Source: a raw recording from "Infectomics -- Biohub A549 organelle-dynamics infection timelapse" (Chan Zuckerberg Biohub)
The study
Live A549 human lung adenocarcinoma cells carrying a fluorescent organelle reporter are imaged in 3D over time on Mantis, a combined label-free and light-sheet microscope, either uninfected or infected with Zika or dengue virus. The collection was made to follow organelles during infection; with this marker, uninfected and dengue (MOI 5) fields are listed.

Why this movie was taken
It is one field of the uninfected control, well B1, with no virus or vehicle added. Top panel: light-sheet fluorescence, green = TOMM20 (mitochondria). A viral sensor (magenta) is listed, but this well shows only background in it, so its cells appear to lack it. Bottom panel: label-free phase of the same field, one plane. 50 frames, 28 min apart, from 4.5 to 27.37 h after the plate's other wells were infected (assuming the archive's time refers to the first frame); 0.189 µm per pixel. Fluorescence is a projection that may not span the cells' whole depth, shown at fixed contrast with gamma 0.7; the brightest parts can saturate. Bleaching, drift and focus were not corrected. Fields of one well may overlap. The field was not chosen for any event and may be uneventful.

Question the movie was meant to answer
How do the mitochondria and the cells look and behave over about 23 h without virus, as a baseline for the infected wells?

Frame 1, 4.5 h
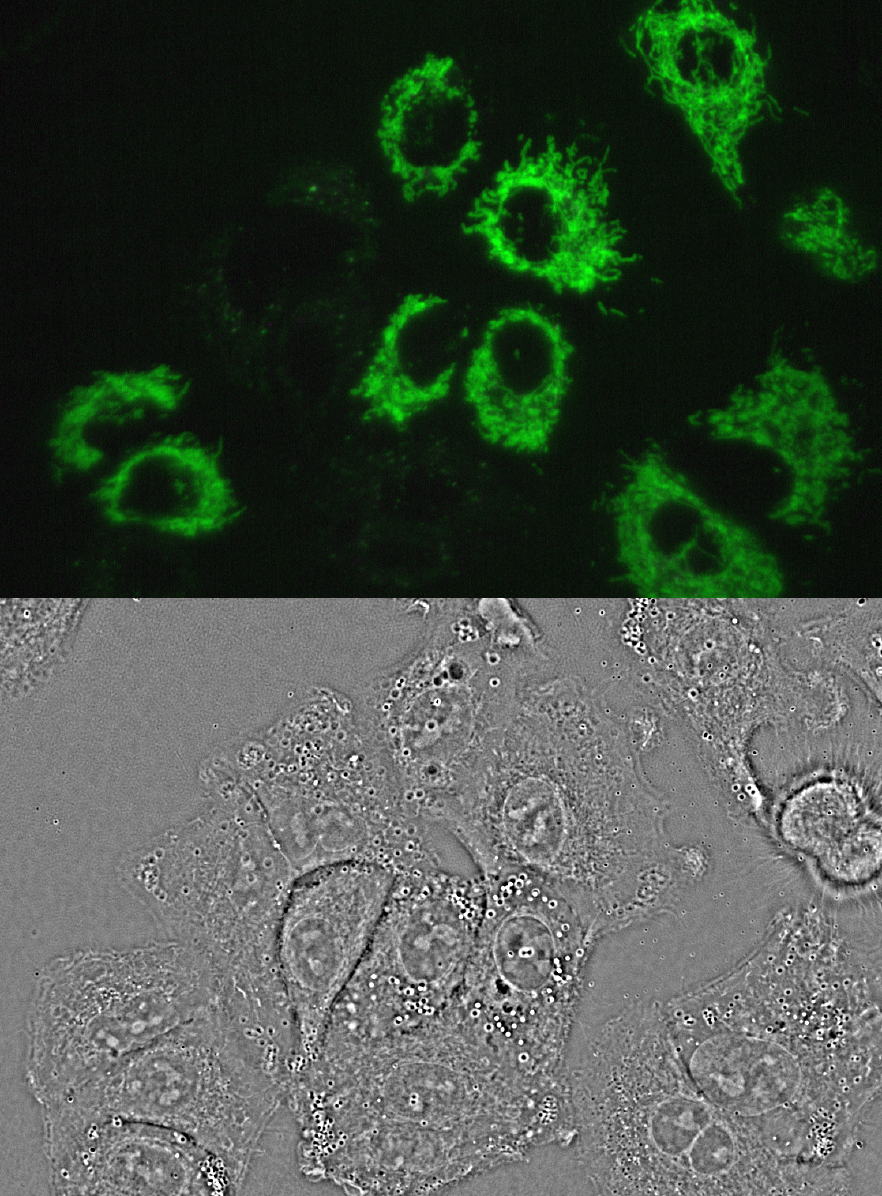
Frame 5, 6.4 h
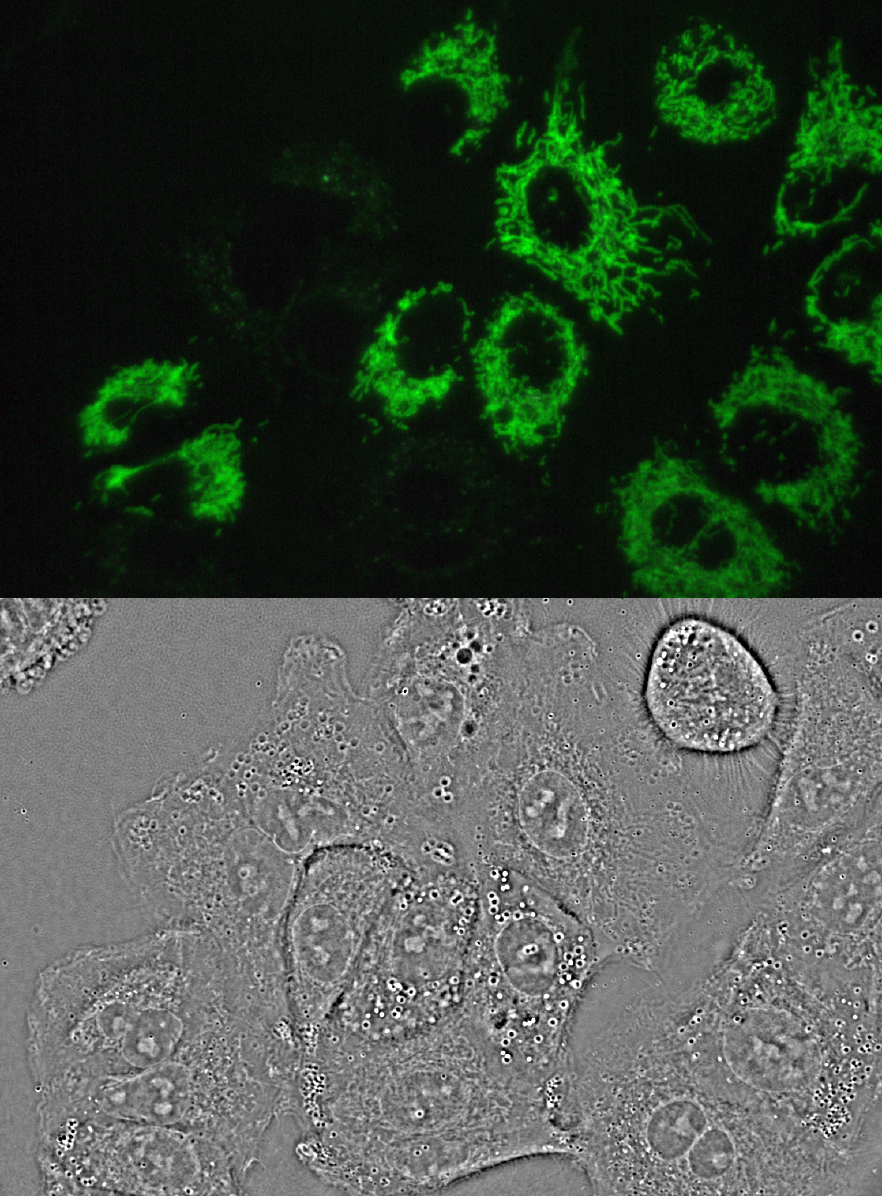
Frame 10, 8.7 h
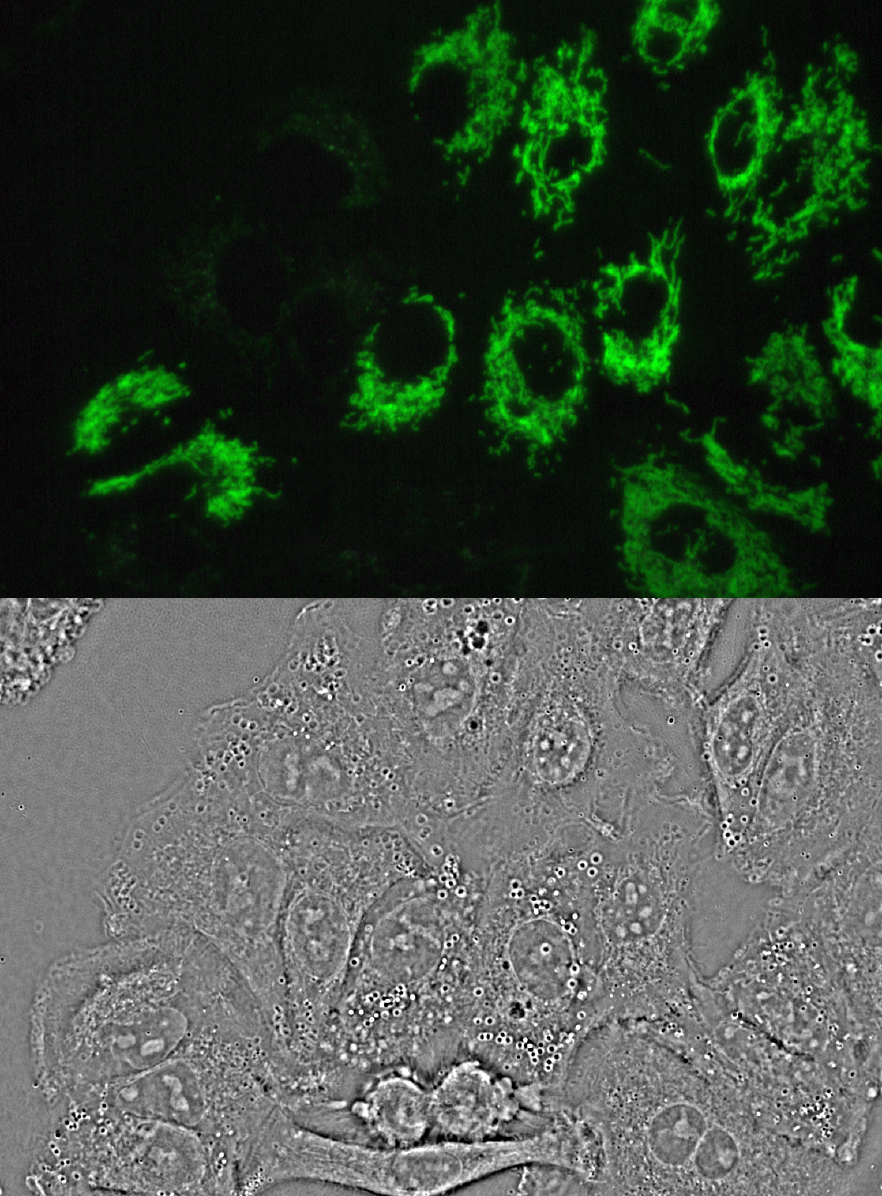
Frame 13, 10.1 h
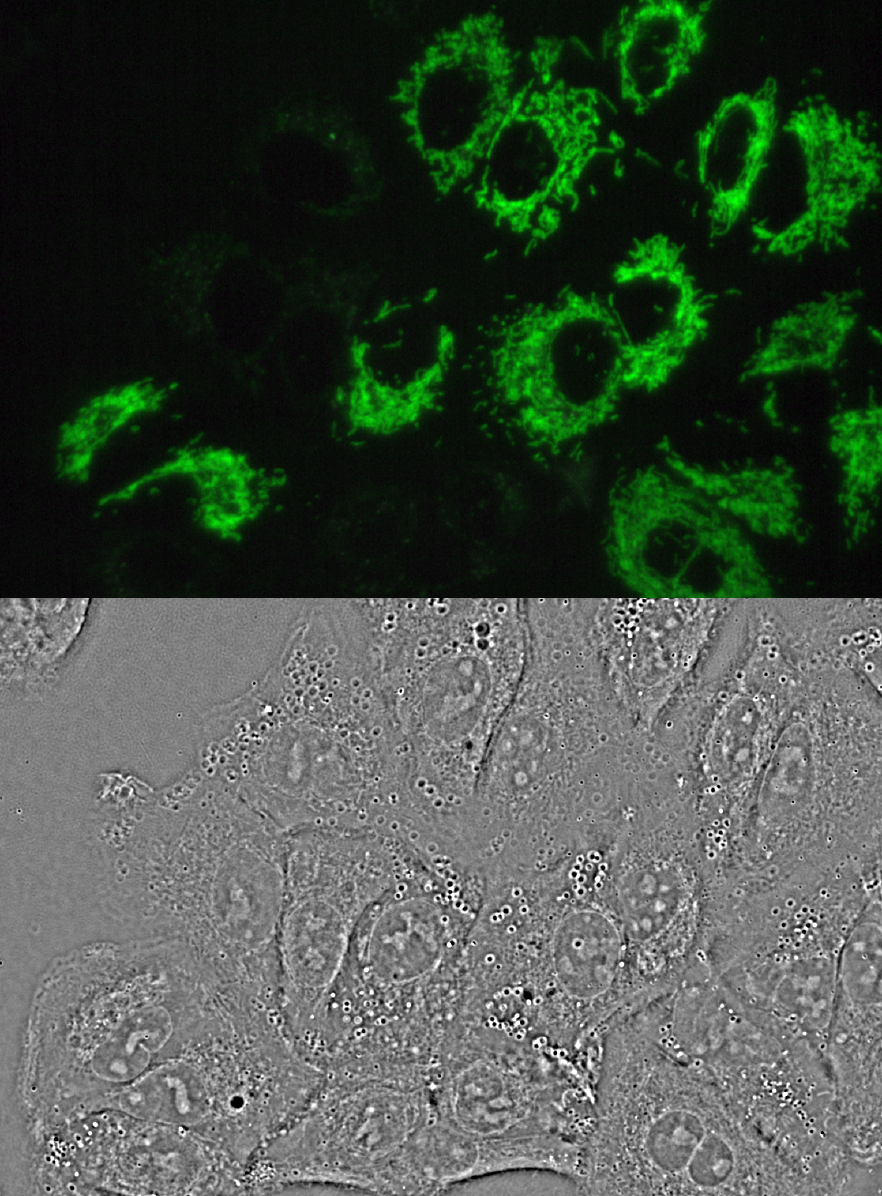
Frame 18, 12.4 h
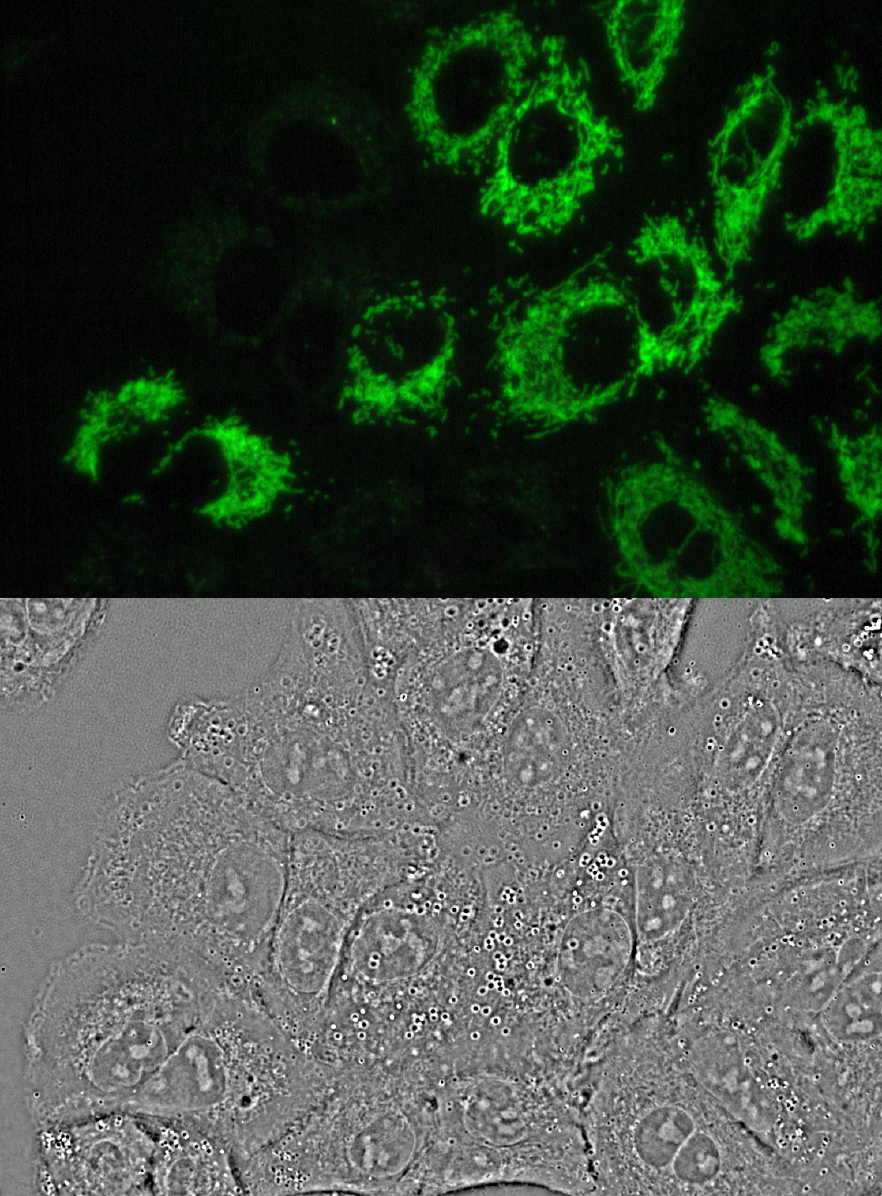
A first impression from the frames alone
Post-mitotic recovery of long mitochondrial tubules seems to slow as the movie goes on. Frames: the right-edge daughters carry long curling tubules by 5.0 h, and the well-spread cell's daughters have long, roughly parallel ones at 7.8 h, one frame after rounding. The 15.7 h daughters hold short pieces and short tubules. The teardrop cell's daughters still have many separate pieces at 20.8 h, and the lower-left daughters at about 24-25 h. Established: mitotic fission is normally reversed by mitofusin- and OPA1-dependent fusion after mitosis. Inference: fusion recovery may weaken with accumulated light dose, medium ageing or crowding, which could also contribute to the small late fall in segment length. A virus comparison matched only by clock time could then confuse this drift with infection. Different lineages, cell thickness and reporter level are strong alternatives, and only about five pairs support the order.

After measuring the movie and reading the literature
No sign that mitochondria recover slower after later divisions
In uninfected lung cancer cells, daughters of later divisions tend to have slightly shorter-looking mitochondria, but in all 19 divisions where the mother could be measured the daughters came back to at least 95% of her mitochondrial length within about 2.3 hours, with no delay in later divisions.

The proposed slowing did not appear when measured, and the experiments that would test fusion itself (lower light dose, delayed start, photoactivation) cannot be run on these files.

Cells break up mitochondria for division and rejoin them on leaving mitosis (review). The reader saw long tubules in early daughters and short pieces in later ones. I followed 21 bright divisions in four uninfected fields, 9 in this movie, and traced mitochondrial runs. A mother could be measured for 19.

Part of the picture is real. Daughters at frames 1-8 are tubular, and those at frames 31 and 40 hold short pieces. Length 1.4-2.3 h after division falls weakly with clock time: pooled rho -0.48, p 0.03, n=21, but not significant in this movie alone. Two late divisions, frames 38-39, contradict the order with tubules already at telophase, and the 25.0 h frame is blurred.

Speed does not fall. All 19 pairs reached 95% of their mother's length within five frames; 5 of 8 early and 10 of 11 later ones within 56 min. One late pair, frame 31, took 140 min, the slowest here, equalled by an early pair elsewhere. With 28-min frames a small change would be missed.

In this movie daughters track their mothers: rho 0.93 in 8 divisions, and the three shortest mothers gave the three pairs seen as short. The same relation is weak in the other fields (0.31 in 11), and absent there by 6-8 frames (0.05). Here, mother brightness also ranks with mother length (0.90), so a real lineage trait cannot be told from reporter level or depth. In two neighbouring B1 fields the daughter/mother ratio leans down with time (-0.71, p 0.11, n=6), which favours the reader but is not significant.

Could processing produce the pattern? Partly. A projection that may miss depth merges or cuts tubules in rounded, thick or crowded cells; gamma, reduction in size and dim signal alter the tracing. These could produce the small field-wide fall (about 5%) and some of the lineage differences, but hardly the separate pieces seen in sparse regions. Saturation is negligible (about 0.1% of pixels or fewer).

The parallel tubules at 7.8 h resemble the outward array at cytokinesis, so they may reflect transport as well as fusion; this is inference.

For these A549 fields, the finding is best read as lineage differences with slight drift. Nothing here extends to infected cells: the one dengue field was measured for drift only.

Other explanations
1. Fusion weakens with light, medium age or crowding (the reader's). For: pooled length falls with clock (-0.48); B1 ratio lean (-0.71, n=6); one slow late pair (frame 31). Against: 10 of 11 later divisions recover within 56 min; after allowing for mother length the clock's partial rho is -0.27 (n=19) and +0.34 in the main movie. Local fluorescent area does not predict length (pooled 0.03), though that is a poor density measure because dim cells are not counted. Needed tests that cannot be run here: lower light dose, delayed start, photoactivation fusion assay. Probability about 0.1.

2. Reporter level, depth or thickness changes the traced length. For: mother brightness against length 0.90 in the main movie; daughter brightness beta 0.37±0.17. Against: partial rho controlling daughter brightness remains 0.91 main and 0.67 pooled; the short pieces are visible in sparse regions. About 0.4 as contributor.

3. Focus or resolution loss. Frame 45 is blurred; main sharpness falls (-0.46). In other2 sharpness rises (0.87) while length falls. Minor.

4. Chance order of few lineages. Main clock trend p 0.17, n=9. Likely contributes.

5. Hand-placed circles including neighbours. Sisters' similarity (rho 0.71, n=17) may be inflated by this.

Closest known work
Nearest, PMC8595210 (opened in passages): review; mitochondria fragment until anaphase and re-elongate at telophase/cytokinesis through mitofusins and OPA1; it also cites Iwata 2020 on daughters that differ in fusion after mitosis. Same: fast return. Left over here: a comparison of each daughter pair with its own mother and with clock time.

PMC4538849 (opened): parallel outward mitochondria at cytokinesis, needing Miro and Cenp-F for spreading; G1 cells inherit a spreading defect. Same: the array at 7.8 h looks alike. Differs: spreading, not length.

PMC3001896 (opened): uneven mitochondrial mass between daughters. Differs: mass, not length.

PMC10620154 (opened): strong light prolongs mitosis in RPE1 cells. Differs: not mitochondrial shape in the passages read.

PMC3542011 (abstract only): fragmentation begins in G2. A mother measured shortly before division may already be shortened.

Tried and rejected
Skeleton branch length failed its positive control and was dropped. One run gave no output; rerun as 30 and 36. Time to 95% of a pair's own later length (pooled rho -0.31) is biased if a pair never recovers, so I replaced it with time to 95% of the mother. Stricter trace setting: main mother-daughter 0.95, other fields 0.27; here the main clock trend is stronger (-0.67, p 0.05, n=9) and denser surroundings go with longer, not shorter, tubules (0.67, p 0.05). First-frame/later length rises with clock (pooled 0.52, p 0.01), opposite to slowing. Six cells followed before or without division showed no consistent fall (rho -0.23 to 0.68). Many correlations were computed and none is corrected for multiple testing.

